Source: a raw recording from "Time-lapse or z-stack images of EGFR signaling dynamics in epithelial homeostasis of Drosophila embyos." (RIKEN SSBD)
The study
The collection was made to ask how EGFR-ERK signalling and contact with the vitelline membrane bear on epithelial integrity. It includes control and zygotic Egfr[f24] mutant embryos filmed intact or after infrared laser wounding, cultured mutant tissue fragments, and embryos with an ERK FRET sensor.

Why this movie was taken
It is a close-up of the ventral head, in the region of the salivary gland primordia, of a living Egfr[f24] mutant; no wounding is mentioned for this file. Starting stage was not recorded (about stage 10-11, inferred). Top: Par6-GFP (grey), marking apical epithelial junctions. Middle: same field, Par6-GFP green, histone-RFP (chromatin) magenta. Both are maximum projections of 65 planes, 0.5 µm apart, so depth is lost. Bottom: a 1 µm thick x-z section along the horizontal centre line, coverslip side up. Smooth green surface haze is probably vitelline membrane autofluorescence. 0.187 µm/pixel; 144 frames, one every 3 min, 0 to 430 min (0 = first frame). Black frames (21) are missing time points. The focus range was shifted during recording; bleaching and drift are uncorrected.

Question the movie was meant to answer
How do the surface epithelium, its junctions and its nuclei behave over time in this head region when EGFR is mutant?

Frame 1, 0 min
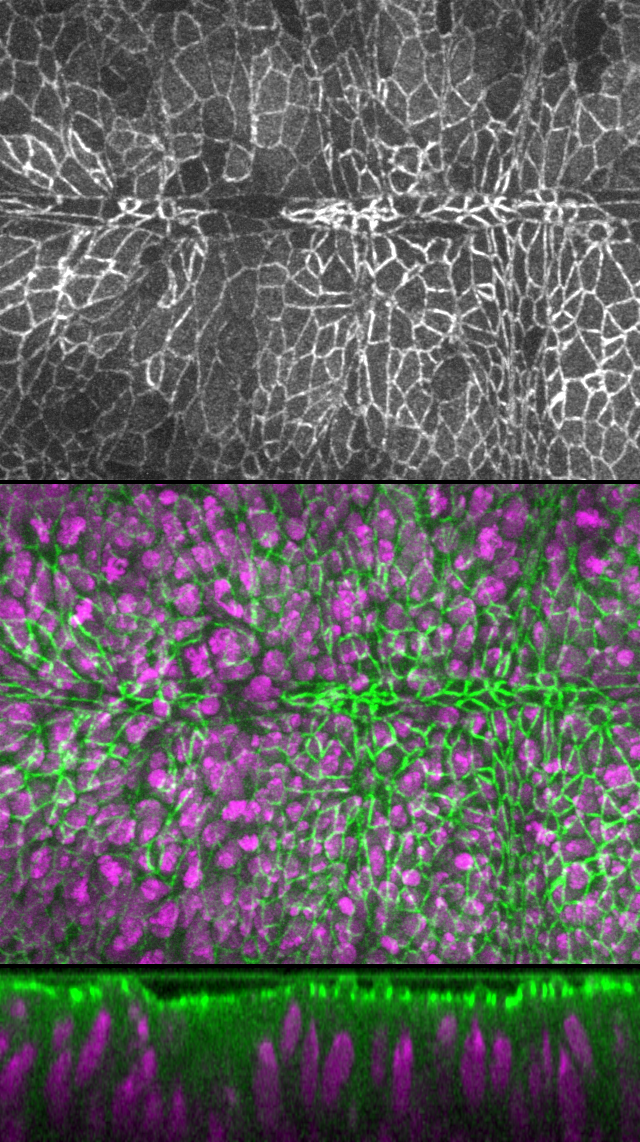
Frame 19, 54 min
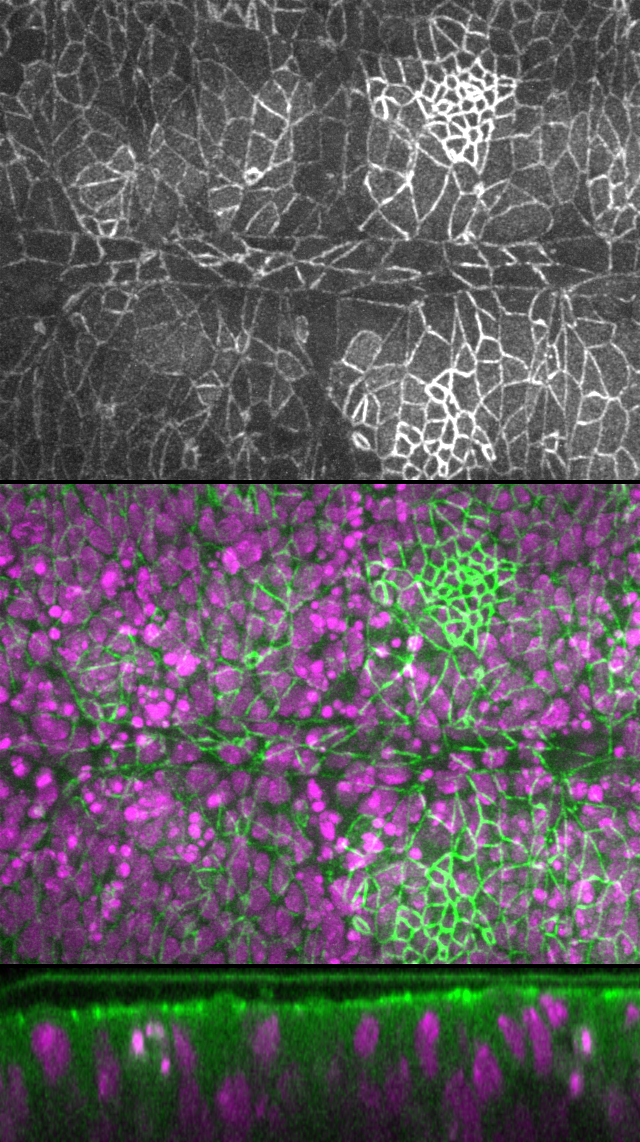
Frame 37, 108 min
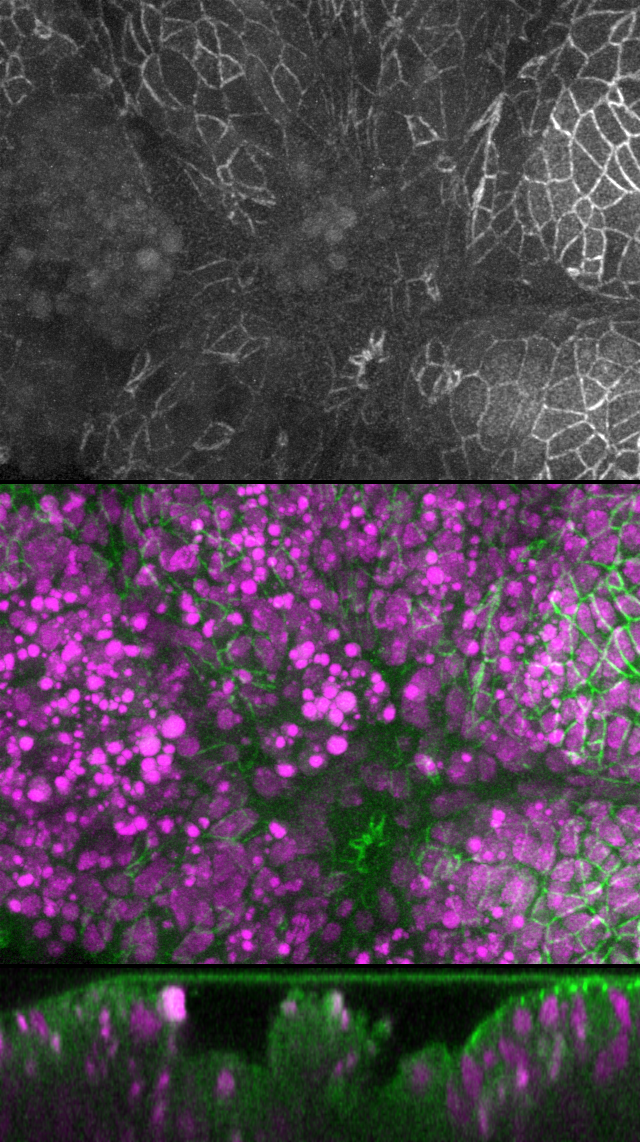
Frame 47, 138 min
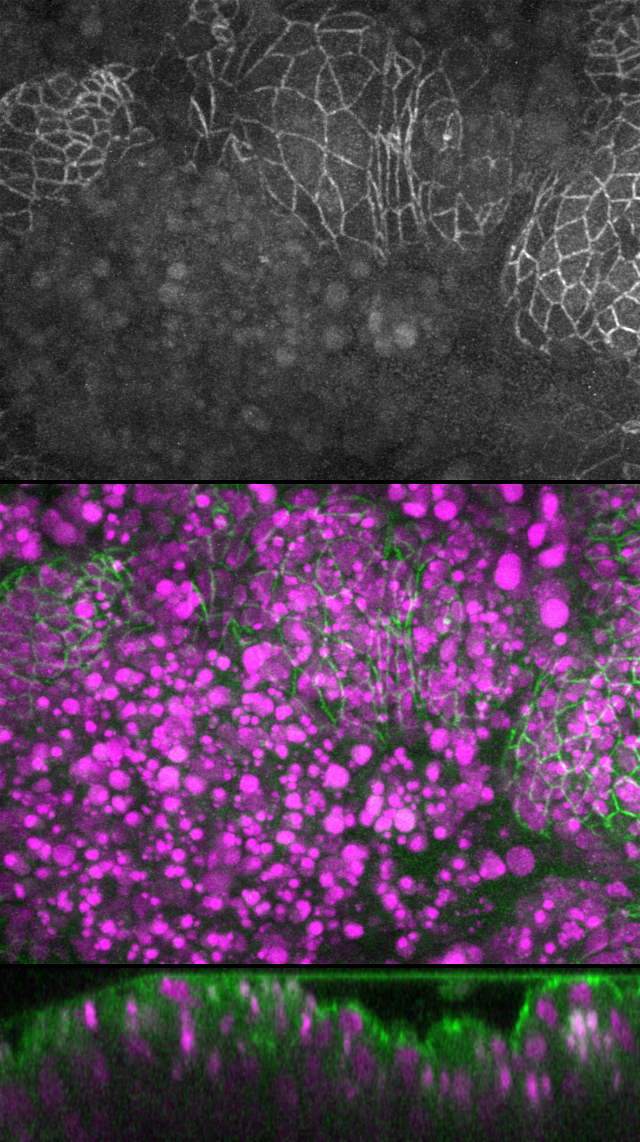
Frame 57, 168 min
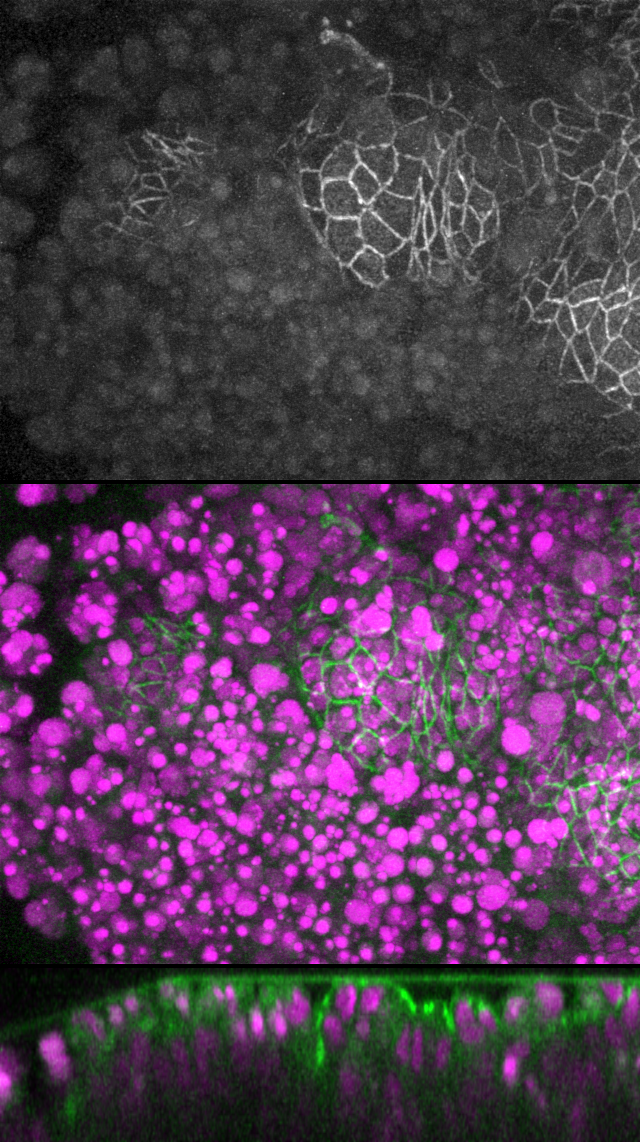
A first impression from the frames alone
Epithelium that stays against the vitelline membrane is the part that survives; detachment comes before the breach. Seen: by about 48 to 84 min the section shows a dark space opening between the midline junction belt and the vitelline membrane, before rounded cells fill a break (84 to 99 min). Regions with broad apices and surface haze, which probably touch the membrane, keep closed Par6-GFP outlines at 108 to 138 min, while the lowered floor becomes the junction-poor field. Fewer small histone-RFP bodies lie in the domes. Inference: contact could support the sheet mechanically or restrict apical exit. Equally, dying regions may simply sink, so contact would be a consequence of health.

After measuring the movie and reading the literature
Mutant skin detaches from eggshell before breaking
In one fly embryo lacking the growth-factor receptor EGFR, the skin along the underside of the head pulled away from the inner eggshell membrane before it came apart, as the authors already reported, but counts across three mutant movies do not support the idea that skin touching the membrane is the part that survives.

What fails comes first. The idea that epithelium touching the vitelline membrane is the part that survives is not supported across the three Egfr[f24] movies. With the centre line cut into ten bins per movie, 12 of 21 bins that detached lost their junctions, but so did 8 of 9 bins with no recorded gap. In the thorax movie 7 of 10 detached bins kept their junctions. In the head movie 8 bins lost theirs without a recorded gap, although my tracer cannot see gaps under about 2 um. Bins are not independent, and no control movie was offered.

What holds is the order of events in this embryo. The sheet lies almost flat against the membrane at 15 min. From about 21-33 min a dark space opens at the anterior end and runs backwards, reaching 5.2, 6.0, 5.4, 4.9 and 1.3 um along the midline at 75 min. All 7 bins that lost junctions had detached first, 36-81 min earlier; looser thresholds give 7 of 8 and 8 of 9. A lone rounded cell occupies the gap at 60 min, a plug of cells at 84 min, and the space is bridged by 93 min. The thorax repeats the order in 3 of 3 lost bins. In the head movie a small pocket is already visible before the first extruded cell appears at the same place.

Using surface haze as a stand-in for contact over the whole field, low haze predicts loss with AUC 0.63-0.77 in this movie. Within strips at the same head-to-tail position this falls to 0.52-0.69, similar to what low starting brightness predicts, and only one of nine tests across the movies passes 0.05. Position, bleaching and depth dimming could explain most of it. The junction signal also falls early where contact persists.

Cause is untested here. Dying tissue might sink: condensed nuclei lie under the sheet as the gap opens, and my body counts were too weak to settle it. The causal evidence is the source paper's: mutant fragments freed from the membrane collapse within 5 h, EGFR+ fragments mostly do not, and embryos unable to undergo apoptosis do not disintegrate.

That paper, PMC10108703, states the finding outright, with Fig. 4F,G very probably showing this file, and discusses both support and barrier roles. The result is therefore already published. What remains is a time course from one midline section and a caution: detachment looks permissive and not decisive, with collapse perhaps spreading from existing breaches.

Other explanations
1. Position and spread: loss follows distance from the advancing anterior front; contact is correlated with position. For: x alone gives AUC 0.54-0.76 (main) and 0.80-0.92 (Fig4G, three early windows), though 0.39-0.42 in two later Fig4G windows; haze weakens within x-strata. Against: one window keeps 0.69, p = 0.04. About 55% as a main contributor; compatible with the best account.
2. Folding or segment identity: grooves and placodes detach and also hold the clustered apoptosis and E-cadherin gaps reported in the paper. Against as sole cause: the devitellinisation experiment. About 35%.
3. Reverse causation, dying tissue sinks. For: condensed nuclei lie below the sheet as the gap opens; in Fig3G a pale rounded nucleus lies beneath the pocket before extrusion. Against: no rise in bright bodies before the gap, but that detector was weak. Not excluded; about 20%.
4. Imaging: bleaching, depth dimming and focus shifts. For: junction signal also falls early in the bin that stays in contact (0.37 to 0.16 from 0 to 60 min), and low starting signal predicts loss as well as haze does. Explains much of the haze-survival correlation (about 40%) and can shift the lags; it cannot make the gap or the extruded cells.

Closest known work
Nearest, opened: PMC10108703. Same dataset by description, same claim, plus the perturbation. Left as new: only a gap time course for one midline section and counts showing exceptions (9 of 21 gapped bins kept; 8 of 9 without recorded gap lost).
PMC6231689 (opened, passages): EGFR loss de-represses hid and causes apoptosis; membrane contact not treated in the passages returned.
PMC3226689 (opened, passages): EGFR/ERK in embryonic wound closure; no membrane support in the passages returned.
PMC11472926 (opened, passages): reduced EGFR/ERK and clustered apoptosis in pupal abdomen; different tissue.
Munster et al. 2019 (integrin attachment to vitelline envelope): not opened, known here only through its citation in PMC10108703.

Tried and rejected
Could the data handling produce it? The gap is read from a 1 um x-z section, not the projection, so its presence is not a projection effect; but the section is fixed at the field centre, so drift moves different tissue into each bin. Junction loss and haze come from maximum projections, where dimming with depth and extruded cells above the sheet can hide junctions. Missing frames (21 in the main movie) limit lags to a few minutes' precision.
Tests needed and not possible: per-cell gap from raw stacks, a control movie, perturbation of the membrane in these embryos, and a valid corpse count before detachment.
- 69-min flow tracking: dragged into the collapse, not decisive.
- Haze map: fails once rounded cells fill the gap, and is contaminated by bright placodes.
- Body detectors: first counts mostly nuclei; second flat with RFP near saturation.
- After about 93 min a zero gap may be rounded cells touching the membrane; tracer also unreliable in deep pits and at isolated frames (e.g. Fig4G frame 16).
- A check's tracked test crashed; rerun as a check.
Changed from first draft: bin counts added, Fig3G pocket re-checked, best account lowered from 70 to 60%.

